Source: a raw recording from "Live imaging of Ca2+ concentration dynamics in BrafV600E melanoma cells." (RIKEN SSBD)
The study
The authors ask what triggers Ca2+ transients in mouse tumour cells, used as a proxy for prostaglandin E2 secretion. They combine intravital two-photon calcium imaging, wide-field imaging of cultured parental and Tbxa2r-knockout melanoma cells, and whole-mouse imaging of luciferase promoter reporters.

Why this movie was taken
It belongs to the promoter-reporter set and is listed as a parental negative control, day 4 after implantation. Anaesthetised mice carry subcutaneous BrafV600E melanomas expressing Akaluc luciferase. The promoter is uncertain: listed as NFAT, but the file is named control and the constitutive CAG promoter was also used. Which tumour has which genotype is not recorded. AkaLumine substrate was injected intraperitoneally before imaging, exact delay unknown; light output depends on its delivery and clearance as well as on reporter amount. Left: reflected light, grey. Right: bioluminescence of the same field, black through red and yellow to white. Cells are not resolved. 30 frames, 65-120 s apart (median 65 s), 0 to 32.3 min; pixel size unknown. Contrast is fixed for this movie alone. Isolated specks are camera noise; black notches or streaks right of saturated pixels are a camera artefact, not signal loss.

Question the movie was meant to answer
Where does light come from in these control mice, and does its intensity change over the recording, and if so how, at each site?

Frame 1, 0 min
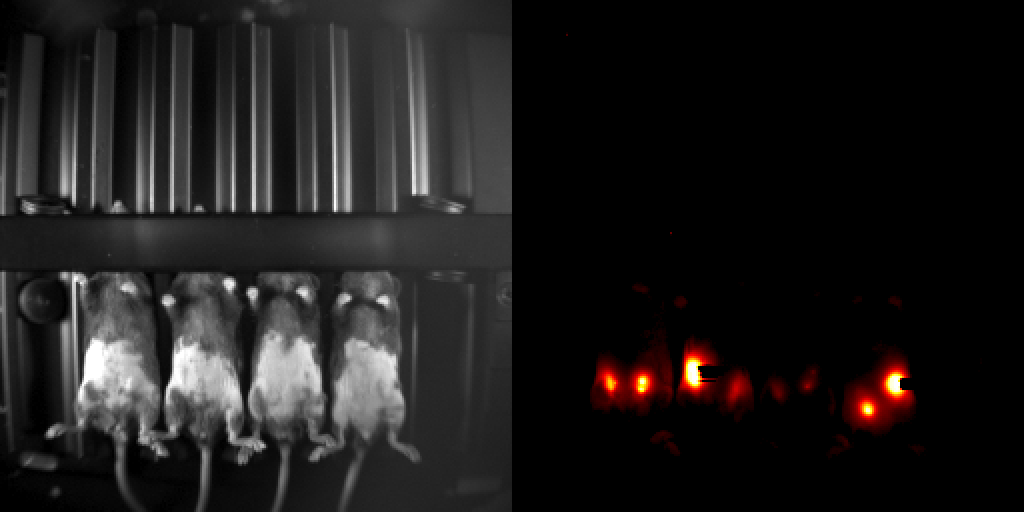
Four anaesthetised mice lie side by side with shaved trunks exposed, each carrying melanoma cells implanted under the skin four days earlier. Inside those cells Akaluc oxidises AkaLumine using ATP and oxygen, emitting red to near-infrared light that crosses skin well. Light from a tumour therefore depends on the number of living, enzyme-containing cells, promoter activity, and substrate arriving from the peritoneum through the blood. If the promoter is NFAT, Ca2+ would act through calcineurin and NFAT to raise transcription, so the enzyme level would integrate past signalling over hours rather than report single transients; CAG would drive expression largely independently of Ca2+. The recording tests how steady this output is over half an hour.

Substrate has already reached the tumours, since light is present from the outset. Each mouse shows two foci, one toward each flank, consistent with paired implants. Output is very uneven: the first mouse has two similar bright sites, the second one saturated and one weak, the third two weak, and the fourth one saturated and one moderate. Cell number, depth, perfusion or expression could explain this; genotype cannot be assigned. The halos are probably photons scattered in tissue, and the faint glow at the paws is probably reflected light or weak background rather than tumour.

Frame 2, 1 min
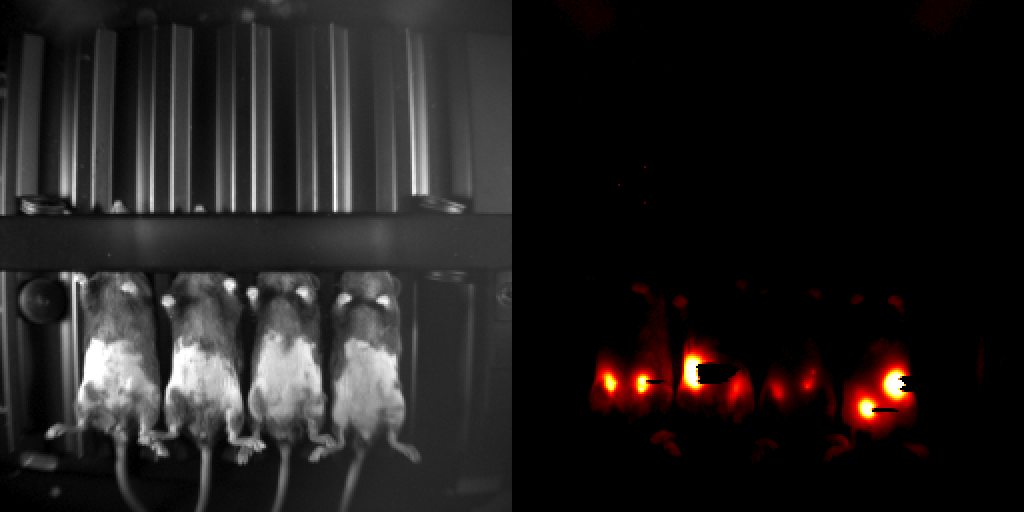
Light output rises in all four mice within about a minute, most likely because AkaLumine is still moving from the peritoneum into the blood and reaching the implants faster than it is consumed or cleared. The third mouse's two weak foci, well below saturation, brighten several-fold, while the weaker site of the second mouse and the outer site of the first roughly double. The fourth mouse's moderate tumour and one of the first mouse's pair now also saturate the camera. The brightest sites were already clipped, so their true gain cannot be read at the core, but their halos widen too.

A rise this fast in every animal argues against new Akaluc: transcription and translation would take longer (in cultured cells an NFAT luciferase reporter first rises about 2 h after stimulation [PMC5855827]), and cell number cannot change appreciably. Substrate supply to enzyme already present fits better under either promoter, so this says nothing about Ca2+ signalling. The unequal gains also show that no single change of exposure or background produced the rise. The third mouse, dimmest and gaining most in proportion, is probably earliest in its uptake. Glow at the paws strengthens as well, as expected if they scatter or reflect tumour light.

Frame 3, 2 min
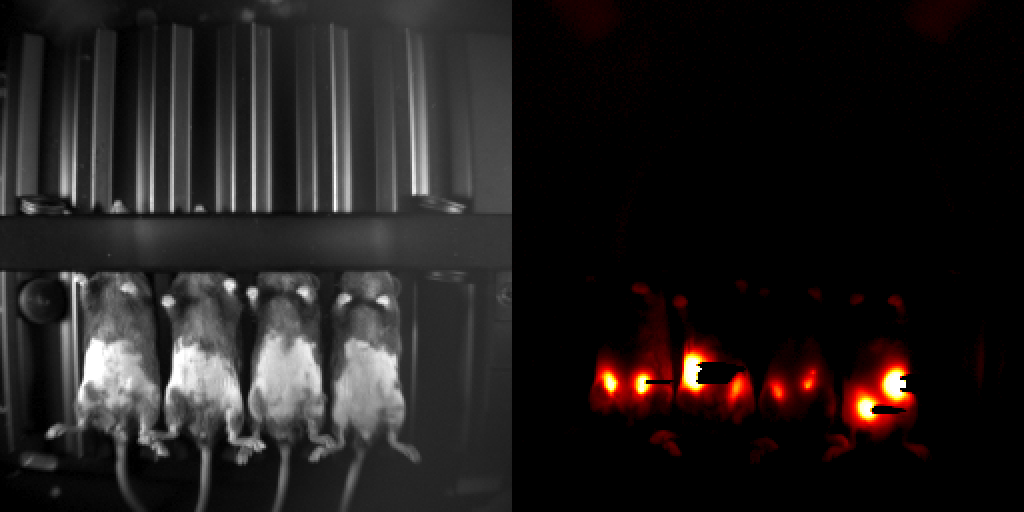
The tumours go on gaining light, which fits AkaLumine still arriving faster than it is used or cleared. The unsaturated sites are the best readout: both weak tumours of the third mouse rise about two and a half-fold at their cores, and the weaker one of the second about doubles. The fourth mouse's lower tumour clips over a larger area, and the first mouse's pair also brightens, by roughly 40% at its rims. The peaks of the already saturated sites remain unreadable, though the halo of the second mouse's brighter tumour still grows.

The paws brighten by roughly 60-75%, in step with the tumours, so their glow behaves like tumour light scattered or reflected from the skin rather than a separate source. Because the gains differ so much between animals, neither a background offset nor a common change in exposure can account for them. The third mouse is probably still early in substrate uptake.

The third mouse's focus on the fourth mouse's side keeps a small secondary spot toward the head, brightening along with the main focus. It may be a separate cluster of implanted cells, or one implant partly shaded by pigmented skin. The foci stay in place, so nothing here suggests tumour spread or a local Ca2+-driven change.

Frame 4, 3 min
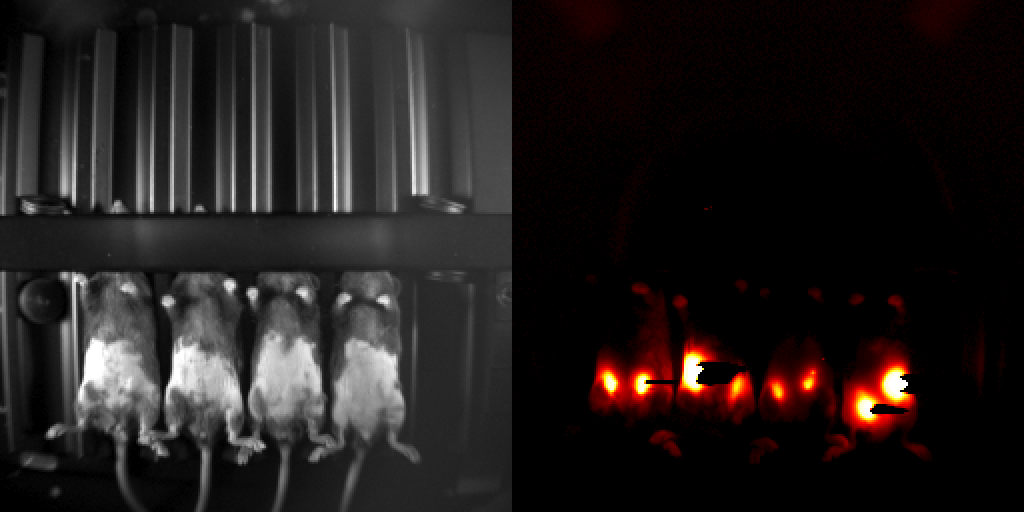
The Akaluc already in the tumour cells is probably still working below its substrate limit, because light keeps rising as AkaLumine builds up in the tissue. Both weak tumours of the third mouse nearly double again at their cores, and the weaker tumour of the second mouse gains about 40%. The fourth mouse's lower tumour and its halo strengthen by about a third. The first mouse's pair gains more modestly, by about 20-25% at its rims, while its bright cores are clipped or nearly so.

The third mouse's two tumours rise together, which points to a shared cause such as substrate carried in that animal's blood. Changing perfusion under anaesthesia could contribute, since blood also brings the oxygen the reaction needs. A Ca2+ response within one tumour would not by itself explain gains in every animal. The steeper climb of the third mouse suggests that its uptake started later or runs more slowly than its neighbours'.

The paws brighten by about 30%, again following the tumours, which supports scattered or reflected tumour light. Faint glow far from the mice strengthens in the same way and is probably stray tumour light in the chamber. No new light-emitting site appears in the animals.

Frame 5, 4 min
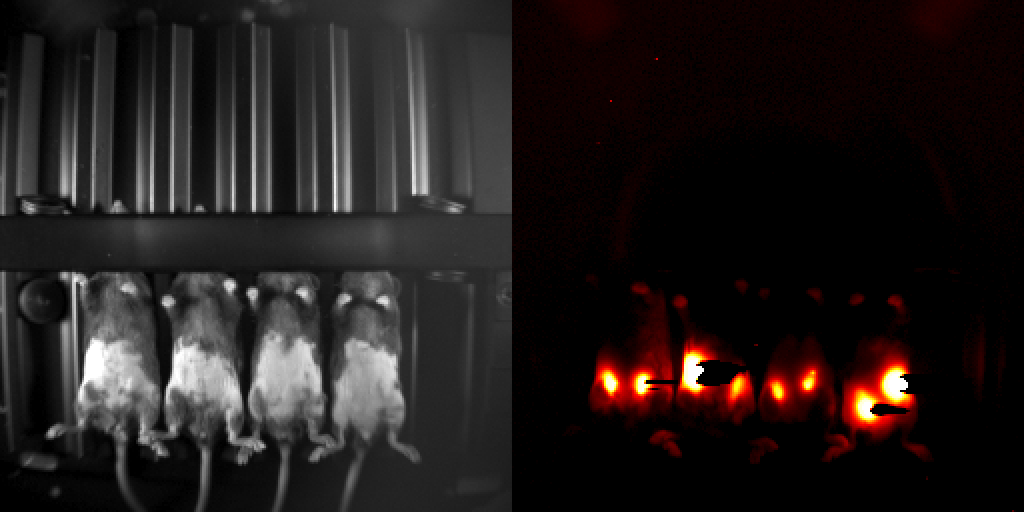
Tumour output is still climbing, so AkaLumine supply to the Akaluc-containing melanoma cells has probably not yet been matched by its consumption and clearance. Both tumours of the third mouse gain more than 40% in about a minute, their bright cores widening in place, while the weaker tumour of the second mouse gains about 15%. In the first mouse, the tumour nearer the second mouse now clips a further part of its core, shown by a second short artefact streak. This supports the earlier suspicion that saturation was hiding a gain there.

The third mouse's two tumours keep nearly the same relative brightness as they rise. That is expected if blood-borne substrate scales light from a fixed amount of enzyme at each site, with cell number, depth or expression setting the difference between them. It offers no sign of a separate Ca2+-driven response in either tumour. Gains are now shrinking in the other mice, so the animals seem to be at different points of substrate uptake. The paws brighten by another 15-25%, still following the tumours they probably reflect.

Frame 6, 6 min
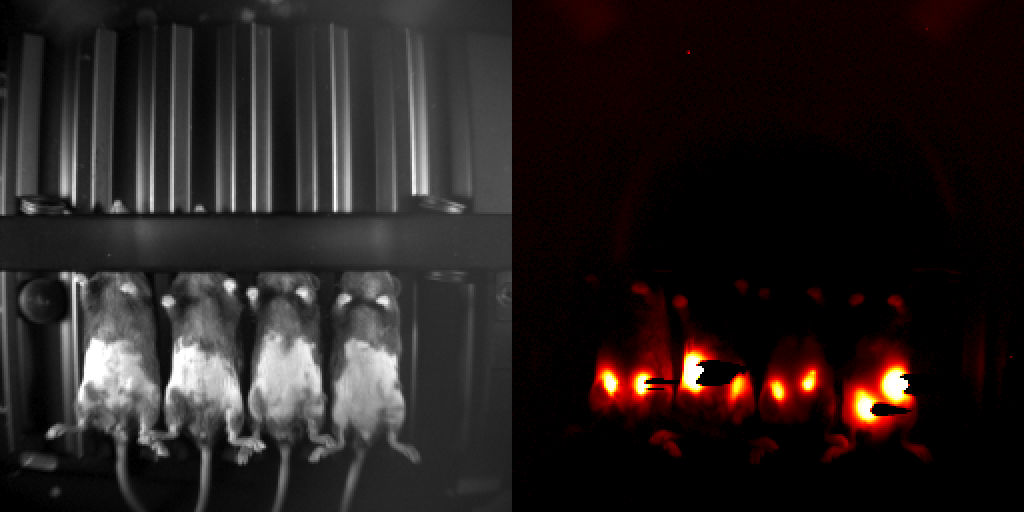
The animals are now separating in their approach to a plateau, probably because AkaLumine uptake is nearly complete at some sites and still under way at others. The third mouse's two tumours go on rising together, each gaining about a third since 4 min. The fourth mouse's lower tumour and the first mouse's pair gain 10-20%, the tumour nearer the second mouse clipping a little more of its core. The second mouse's weaker tumour gains about 10%.

The brightest implants are the first to slow. The halo of the second mouse's brighter tumour hardly grows, and that of the fourth mouse's upper tumour gains only 5-10%. Supply there may be coming close to balancing consumption and clearance, although Akaluc nearing its substrate limit would look similar.

The matched rise of the third mouse's pair fits substrate kinetics better than independent Ca2+ responses. It does not identify the promoter, because stable enzyme would give these curves under NFAT or CAG. The cores of the large clipped tumours could still be changing unseen. The animals hold their position, and no new source appears.

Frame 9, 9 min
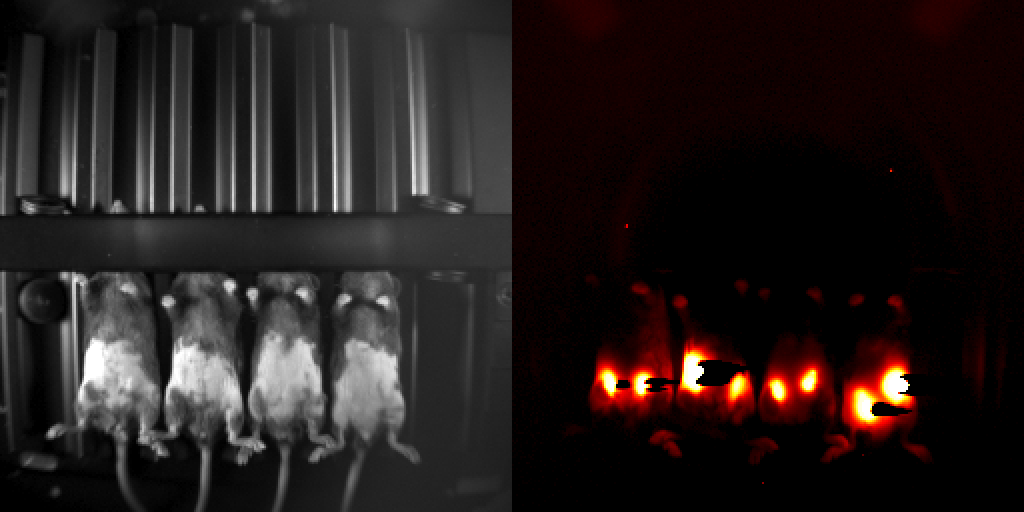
Most tumours are still gaining light, so AkaLumine uptake is probably unfinished in every mouse, while the brightest site in the second mouse and the upper one in the fourth are near their maximum. The second mouse's weaker tumour gains about 60% between 6 and 9 min, and the third mouse's pair gains 40-55% with its two members in step. The fourth mouse's lower tumour gains about 30% at its rim.

The first mouse's pair also rises, by about 15-30% at its rims. Its outer tumour, previously unclipped, now saturates the camera: the artefact beside it first shows at about 7 min and widens through 9 min, while the artefact at its partner thickens over the same period.

Because both members of the first and third mice's pairs climb together, blood-borne substrate remains the simplest cause. Paired Ca2+ responses are a less economical explanation, as new Akaluc would have to accumulate in both within minutes. The second and fourth mice differ from this. One tumour in each is already level, with its halo changing little, while its partner still climbs, so local delivery, perfusion or enzyme saturation probably also shapes the curve.

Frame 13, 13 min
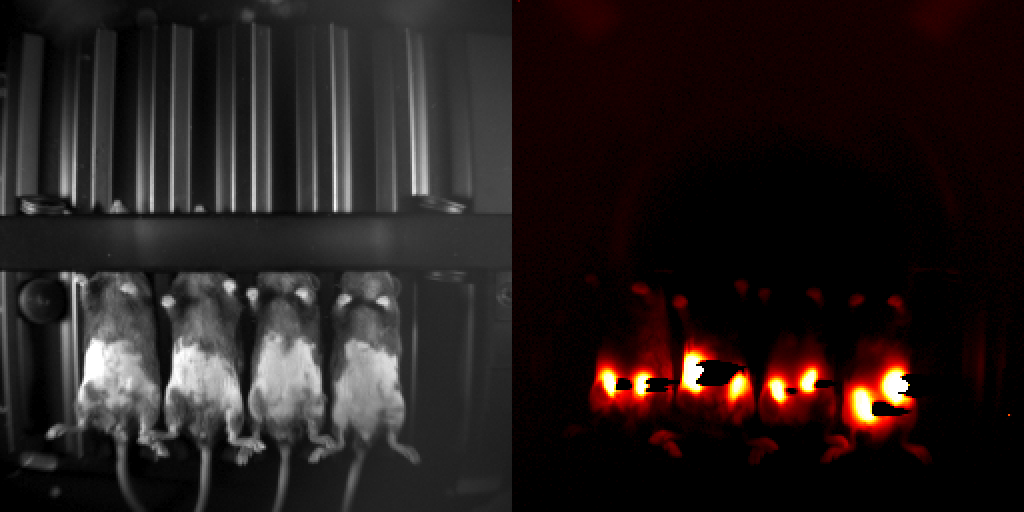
The third mouse's tumours are still clearly gaining light, so AkaLumine supply probably continues to outpace its loss there. Both cross the camera's ceiling: the tumour on the fourth mouse's side first shows a clipping artefact at about 11 min, and its partner follows faintly at 12 min and clearly by 13 min. The rim and halo of that partner brighten by more than half between 9 and 13 min, so the gain is real and not just a threshold crossing.

The staggered crossings need not mean separate responses. Two sites sharing one blood supply of substrate, with slightly different peak brightness, would reach a fixed ceiling at different times.

The second mouse's weaker tumour gains 25-30% and the fourth mouse's lower tumour about 40% at its rim. The first mouse's outer tumour rises more slowly and its partner is almost level. Meanwhile the halo of the second mouse's brightest tumour has fallen by roughly 10% on its head side, and the fourth mouse's upper tumour is starting to dim. Partners in these two mice are therefore moving in opposite directions, which a single blood substrate curve would not produce unless uptake or loss differs locally.

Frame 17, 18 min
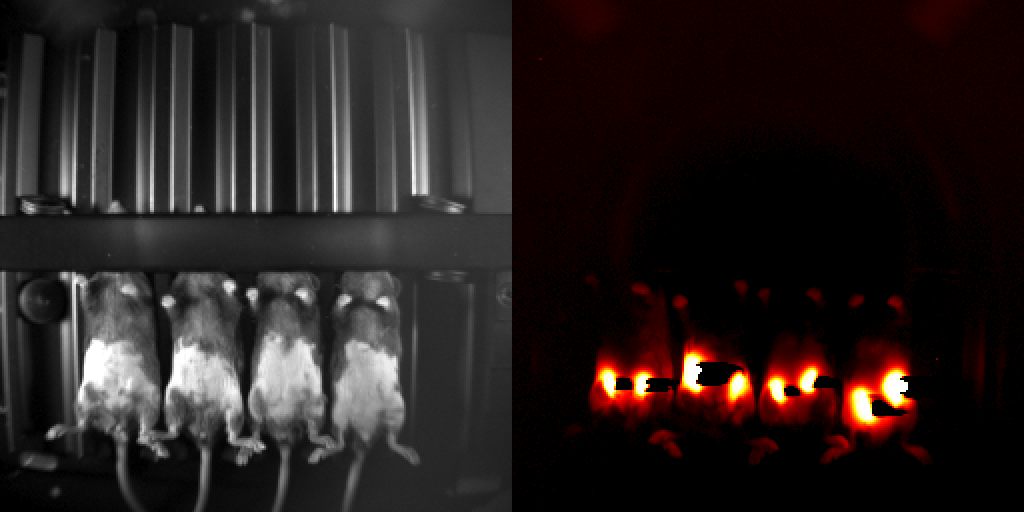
Two bright tumours are now losing light while others still gain, so loss of AkaLumine probably exceeds its supply at some implants and not at others. The head-side halos of the second mouse's brighter tumour and the fourth mouse's upper tumour shrink by about a fifth between 13 and 18 min. The glow that the former casts on the first mouse's flank fades with it. Washout or consumption of substrate, falling perfusion under anaesthesia, or local shortage of oxygen or ATP could each do this.

Their partners do not follow: the fourth mouse's lower tumour gains about 10% and the second mouse's weaker one rises about as much, touching the camera's ceiling faintly at 17 min. The third mouse's pair is still rising too, its halos gaining 20-35% as the clipping artefacts widen stepwise. The first mouse's outer tumour is still gaining and its partner is nearly level.

Opposite trends within one animal mean that local conditions now matter as well as blood-borne supply. They need not reflect Ca2+ signalling, since Akaluc made under NFAT control would change too slowly, and the reporter would not show individual Ca2+ transients anyway.

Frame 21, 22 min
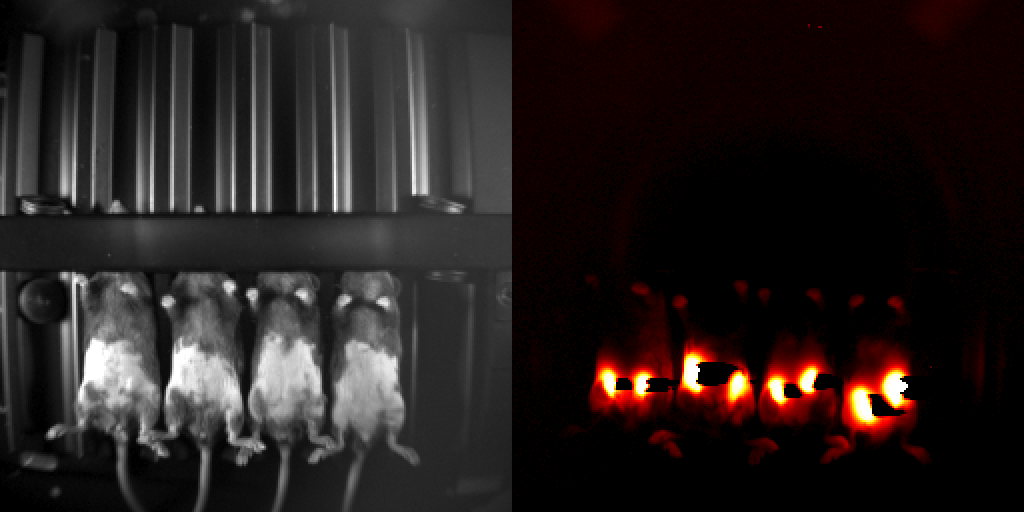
The tumours are following different courses, probably because AkaLumine supply and loss are balanced in some implants and not in others. The second mouse's brighter tumour and the fourth mouse's upper tumour keep dimming, their head-side halos losing another 15-20% between 18 and 22 min. The first mouse's outer tumour is now about 10% dimmer at its rim than at 18 min, while its partner is steady.

The third mouse's pair is still rising slowly, with the halo of the tumour nearer the second mouse growing by 15-25% and the clipping artefacts thickening. The fourth mouse's lower tumour reaches a plateau, gaining only about 5%, although more of its core clips. The second mouse's weaker tumour stays near the camera's ceiling and varies by 10-20% from frame to frame, with a faint artefact at 21 min. Neighbouring implants do not share that flicker, so it may come from slight movement such as breathing, or from local blood flow.

Sustained light at most sites shows that substrate, oxygen and ATP still support the reaction there. The falling sites may be short of any of these. None of these courses distinguishes NFAT-driven from CAG-driven enzyme.

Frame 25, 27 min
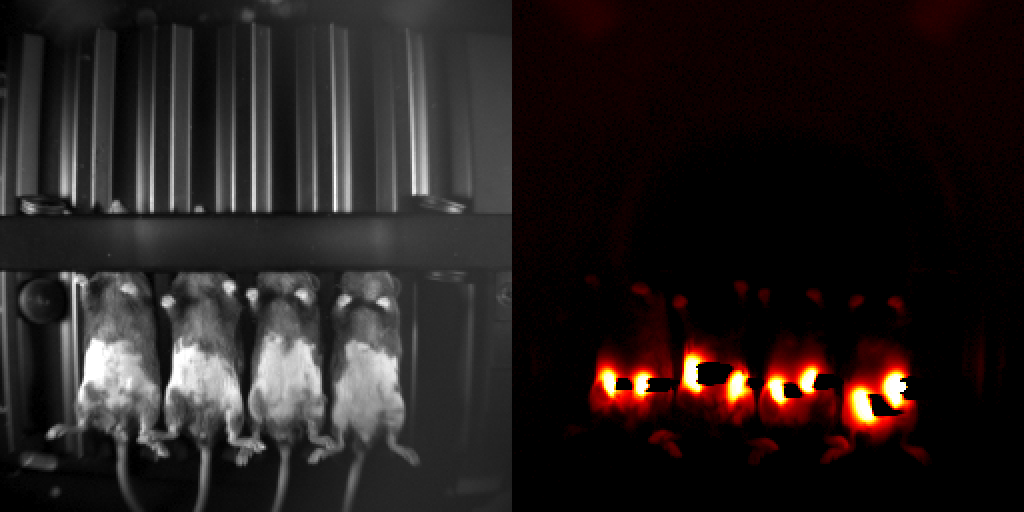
The second mouse's two tumours are moving apart: the weaker one is at the camera's ceiling while the brighter one goes on losing light. The weaker tumour shows a clear clipping artefact at 27 min, when its halo is also wider. Its light swings by up to about 20% between neighbouring frames, with a fall at 23-25 min and a recovery by 27 min, so a slow net gain is mixed with fluctuation, perhaps from breathing movement or local blood flow. Its partner's head-side halo falls by about a fifth between 22 and 27 min, and the fourth mouse's upper tumour dims by about as much.

The third mouse's pair is levelling off, gaining only a few per cent, and the fourth mouse's lower tumour and the first mouse's pair are nearly steady.

Failure of substrate, oxygen or ATP common to all the animals would lower every tumour, so the decline is local to particular implants. With the main cores clipped, the halos are the best readout of it. The weaker tumour's ceiling crossing alone is not evidence of a Ca2+ response or new Akaluc.

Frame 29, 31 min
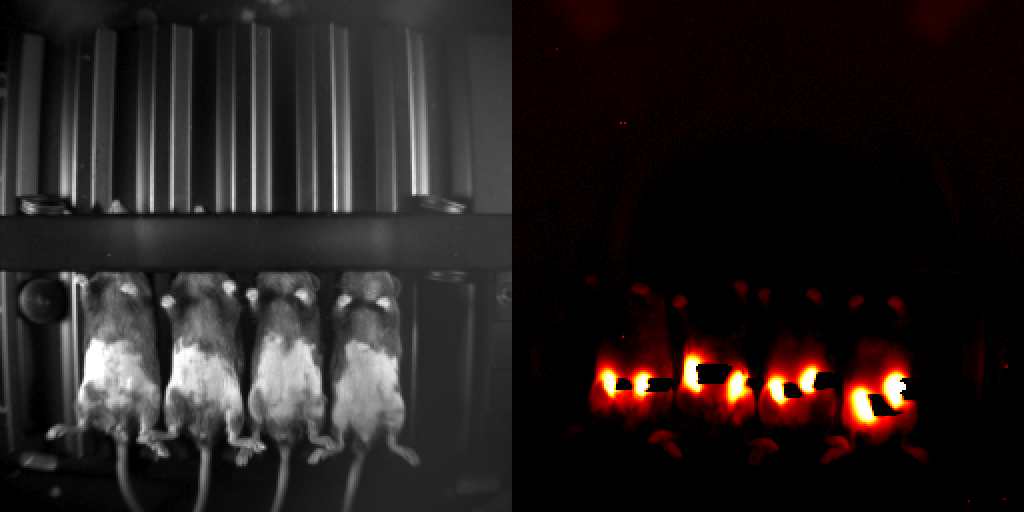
Part of the tumour set holds a plateau while part continues to dim, so AkaLumine loss now probably outweighs supply at several implants. From 27 to 31 min the head-side halos of the second mouse's brighter tumour and the fourth mouse's upper tumour each lose about another 15%. The first mouse's outer tumour falls by about 10% at its rim and its clipped area narrows. The third mouse's pair, the fourth mouse's lower tumour and the first mouse's inner one stay within a few per cent.

The second mouse's weaker tumour shows its clipping artefact at 27 and 28 min, loses it at 29 and 30, and shows it again at 31 min with a wide halo. It is therefore fluctuating around the ceiling, with movement or local blood flow a likelier cause than a changing reporter. Any slow climb is hard to separate from this.

Across the recording, light comes from the same implant sites. It rises early in every mouse, but the brightest sites peak first and fall, and the initially dimmest plateau late. Substrate uptake and local loss acting on enzyme already present can explain this. It gives no evidence of changing Ca2+ signalling or promoter activity, and cannot exclude either.

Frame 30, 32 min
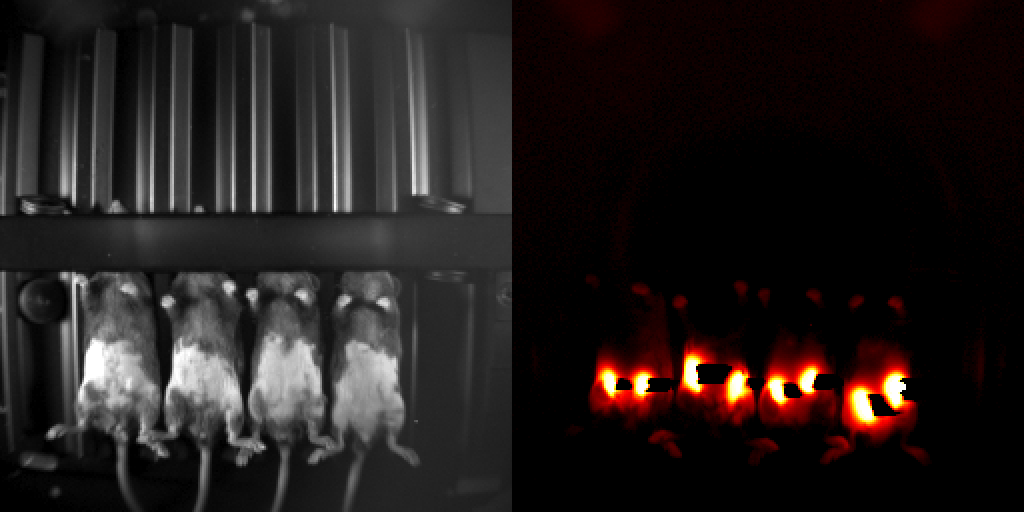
The tumours end the recording in different states. AkaLumine supply probably still about matches its loss in the third mouse's pair, the fourth mouse's lower tumour and the first mouse's inner one, which hold steady between 31 and 32 min. The fourth mouse's upper tumour dims by another 5%, and the second mouse's brighter tumour and the first mouse's outer one by 1-2%. The second mouse's weaker tumour stays at the camera's ceiling, and the animals lie still under anaesthesia.

The two early bright tumours have clearly entered a falling phase: their head-side halos are about 60% dimmer than at their maximum in the first 10 min. That halo loss, a halving in about 15-20 min, is quicker than the roughly 40-min half-life of AkaLumine in mouse serum reported elsewhere [PMC4911627]. Falling blood substrate alone is therefore an incomplete explanation, and local consumption, perfusion or oxygen probably contributes.

A slowly integrating reporter cannot show whether brief Ca2+ transients occurred. Differences in brightness or time course between tumours still cannot be assigned to genotype or promoter activity.

